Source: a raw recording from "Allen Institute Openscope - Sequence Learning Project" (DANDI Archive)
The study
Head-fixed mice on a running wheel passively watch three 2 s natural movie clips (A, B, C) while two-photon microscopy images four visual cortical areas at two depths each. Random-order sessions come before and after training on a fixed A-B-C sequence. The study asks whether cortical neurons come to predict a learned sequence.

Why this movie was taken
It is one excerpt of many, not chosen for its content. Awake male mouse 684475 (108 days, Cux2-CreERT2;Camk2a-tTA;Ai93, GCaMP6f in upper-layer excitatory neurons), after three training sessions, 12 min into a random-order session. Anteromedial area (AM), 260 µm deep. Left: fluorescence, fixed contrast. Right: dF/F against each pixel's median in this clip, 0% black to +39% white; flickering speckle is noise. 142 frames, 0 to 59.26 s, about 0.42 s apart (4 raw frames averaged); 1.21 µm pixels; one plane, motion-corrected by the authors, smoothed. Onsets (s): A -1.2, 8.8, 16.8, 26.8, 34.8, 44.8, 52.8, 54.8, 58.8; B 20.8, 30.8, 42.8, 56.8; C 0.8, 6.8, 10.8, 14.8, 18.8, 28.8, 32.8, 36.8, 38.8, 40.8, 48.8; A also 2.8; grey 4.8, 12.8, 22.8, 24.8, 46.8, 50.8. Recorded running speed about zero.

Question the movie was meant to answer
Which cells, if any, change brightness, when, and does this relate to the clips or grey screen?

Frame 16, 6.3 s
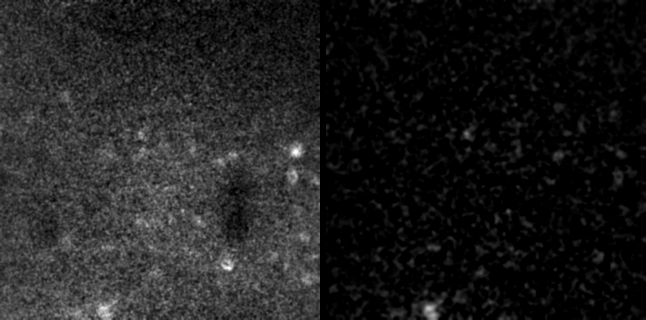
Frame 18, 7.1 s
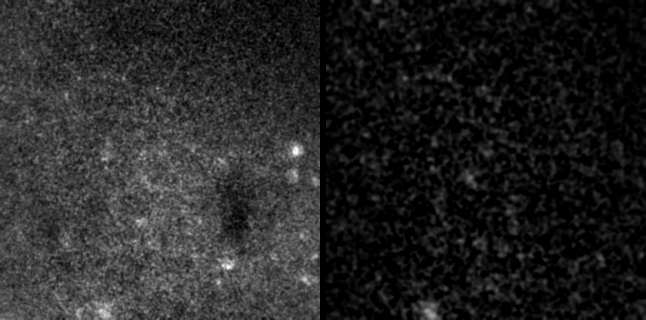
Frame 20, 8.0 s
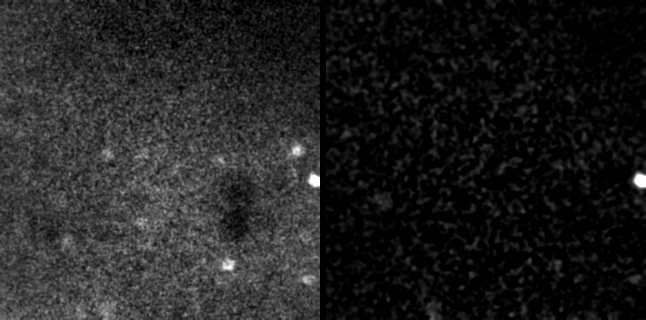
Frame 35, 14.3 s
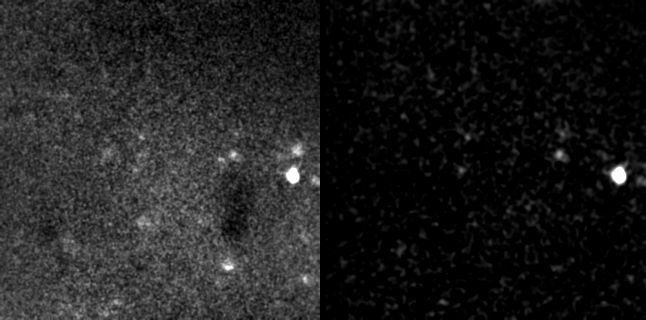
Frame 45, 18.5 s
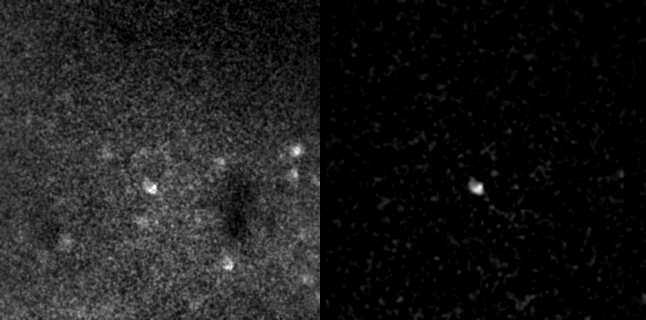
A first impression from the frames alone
The 'neuron above the vessel' is probably two neurons with different histories. Seen: the rises at 6.3 to 6.7, 13.4 to 14.3 and faintly 26.9 s sit at one position, nearer the middle of the field; those at 47.1 to 49.6 and 59.3 s sit about one soma width or more farther toward the neuron beyond the vessel. Fluorescence shows the same offset at 13.4 versus 49.6 s, while resting cells do not shift. The notes treat them as one. Split, the first was raised late in or just after grey, and the second was raised alongside the neuron beyond the vessel in its 47.5 s state and at 59.3 s. Inference: shared input or a shared assembly for the second pair, although it was not evident in the states at 14.3, 24.0 and 42.0 s.

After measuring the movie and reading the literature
Two neighbouring cells were mistaken for one
A flickering 'neuron' beside a blood vessel is really two separate sources about 19 micrometres apart that were never clearly bright together in this one-minute clip, while the idea that one of them works as a team with a bright neighbour rests on only two coincidences.

The key test of a shared assembly, correlating the two cells over the whole session, cannot be run: only one minute is available. What could be tested mostly went against it.

The 'neuron' above the vessel is two sources. All 21 of 21 single-frame peaks lie at one of two places 19 µm apart (8 and 13 frames), none between. Landmarks moved at most 0.7 px against a 15.7 px offset. The first source, P1, is bright in three events (about 6, 13-15 and 26.5 s), the second, P2, from 47.1 to 53.4 s with dips and at 59.3 s. They are uncorrelated (-0.04) whatever the neuropil correction, and never clearly high together. The 26.9 s rise also includes a third cell.

Identity is inferred. P1 lies on a bright soma in a session a week earlier, within about 4 px of alignment error. P2's site is silent in both other sessions, 10-15 µm deeper, and its profile is elongated, so it may be a small soma cap or another cell's dendrite. It is not a dendrite of N, the neuron beyond the vessel: it was dark in 3 of 3 earlier long N bouts and bright while N was near baseline.

Both P2 onsets coincide with an N onset (2 of 2, post hoc p 0.021). But a third cell also scores 2 of 2, and P2 correlates more with it (0.46) than with N (0.23), as does P1 with N (0.30). P2-N correlation vanishes without one episode. Shared input is untested; chance or brain state suffices. A link to grey is likewise unresolved: 3 of 3 P1 events start in grey, other greys gave none, and P2 scores on grey too.

Could processing cause it? Averaging four frames (0.42 s) and smoothing can blur timing, making coincidence looser, but cannot move a spot 15.7 px while neighbours stay still. The dF/F panel is not needed: the split was measured in the fluorescence panel. One optical plane merges depth, so out-of-plane dendrites remain possible; drift over the clip was not seen. Excerpting one minute makes 'never together' and the coincidences small-sample statements. N saturates the display.

The record gives no traces and no paper was found. That neighbours contaminate one trace, and that the spatial profile reveals it, is known (PMC8815790). What is left is a correction to the notes on one spot in one clip.

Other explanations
1) One soma moved by the brain: excluded (<1%); landmarks moved at most 0.7 px against 15.7 px.
2) P2 is a dendrite of N: about 3%. For: N's process points that way, a faint band in the N-seed map, a noisy streak in frame 142. Against: P2 dark in 3 of 3 earlier long N bouts, and 5-8 SD at frames 122-124 and 126-128 while N is -1.4 to 3.9 SD.
3) P2 is a dendrite of another cell: about 20%. A dendrite of the cell above N passes near this area in rec_16014920, and P2's elongation and silence elsewhere fit. Not excluded.
4) Axial drift bringing P2 into plane late: unlikely (about 3%); three resting cells' quarter medians change by about 1% or less and field structure correlates 0.95-0.96 across all quarters. The last quarter is marginally the least similar (0.951-0.957).
5) Spill or neuropil from N: about 1%; over 45 px away, and the result holds for every neuropil coefficient.
6) P2-N assembly: about 7%.
7) Grey drives P1: 3 of 3 P1 events begin in grey or grey pairs (p 0.007, uncorrected, post hoc), but the greys at 46.8 and 50.8 s gave none and delays differ (~0.2 to over 3 s). P2 shows a grey score too (p 0.021; grey plus 1 s, no shift of 141 as large), from essentially one long episode. So 'P1 is the grey cell' does not separate the two. Cannot tell.

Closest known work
Nearest: PMC8815790 (TUnCaT; opened at passages). Same: neighbouring cells, dendrites and background put false transients in one neuron's trace, and the spatial profile at each transient identifies the source; tested on Allen two-photon movies. Different: a general method, not this field or area. Left as new: only that this one spot in this one clip needs splitting.
PMC8376248 (opened at passages): ensembles in awake mouse visual cortex, some stable for weeks and some seen in one session only; cell loss attributed partly to small z displacement. Same kind of coactivity question, but with many cells and sessions.
PMC5661356 (ABLE, demixing overlapping cells; abstract only) and PMC10192216 (soma and dendrite imaging; abstract only): leads, not opened.

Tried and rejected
Motion, whole-field and local, at all event groups: too small. Axial drift by quarters: not seen. N-bout images as a test for an N dendrite: P2 absent in three. Neuropil coefficients 0, 0.5, 0.7, 1: no change. P2-N without frames 112-120: gone. Coincidence with N for 19 other cells: P2 not unique. Other sessions: P1 found in one, P2 in none; the same search finds N in both. P1 was not found in rec_16015000 (4.5 SD, within the search null of up to 6.6). Limits: N clips at the display maximum, so its plateau size is not measured; z scores use two slightly different control scalings. Not runnable: whole-session correlation, raw unaveraged frames, authors' ROIs.

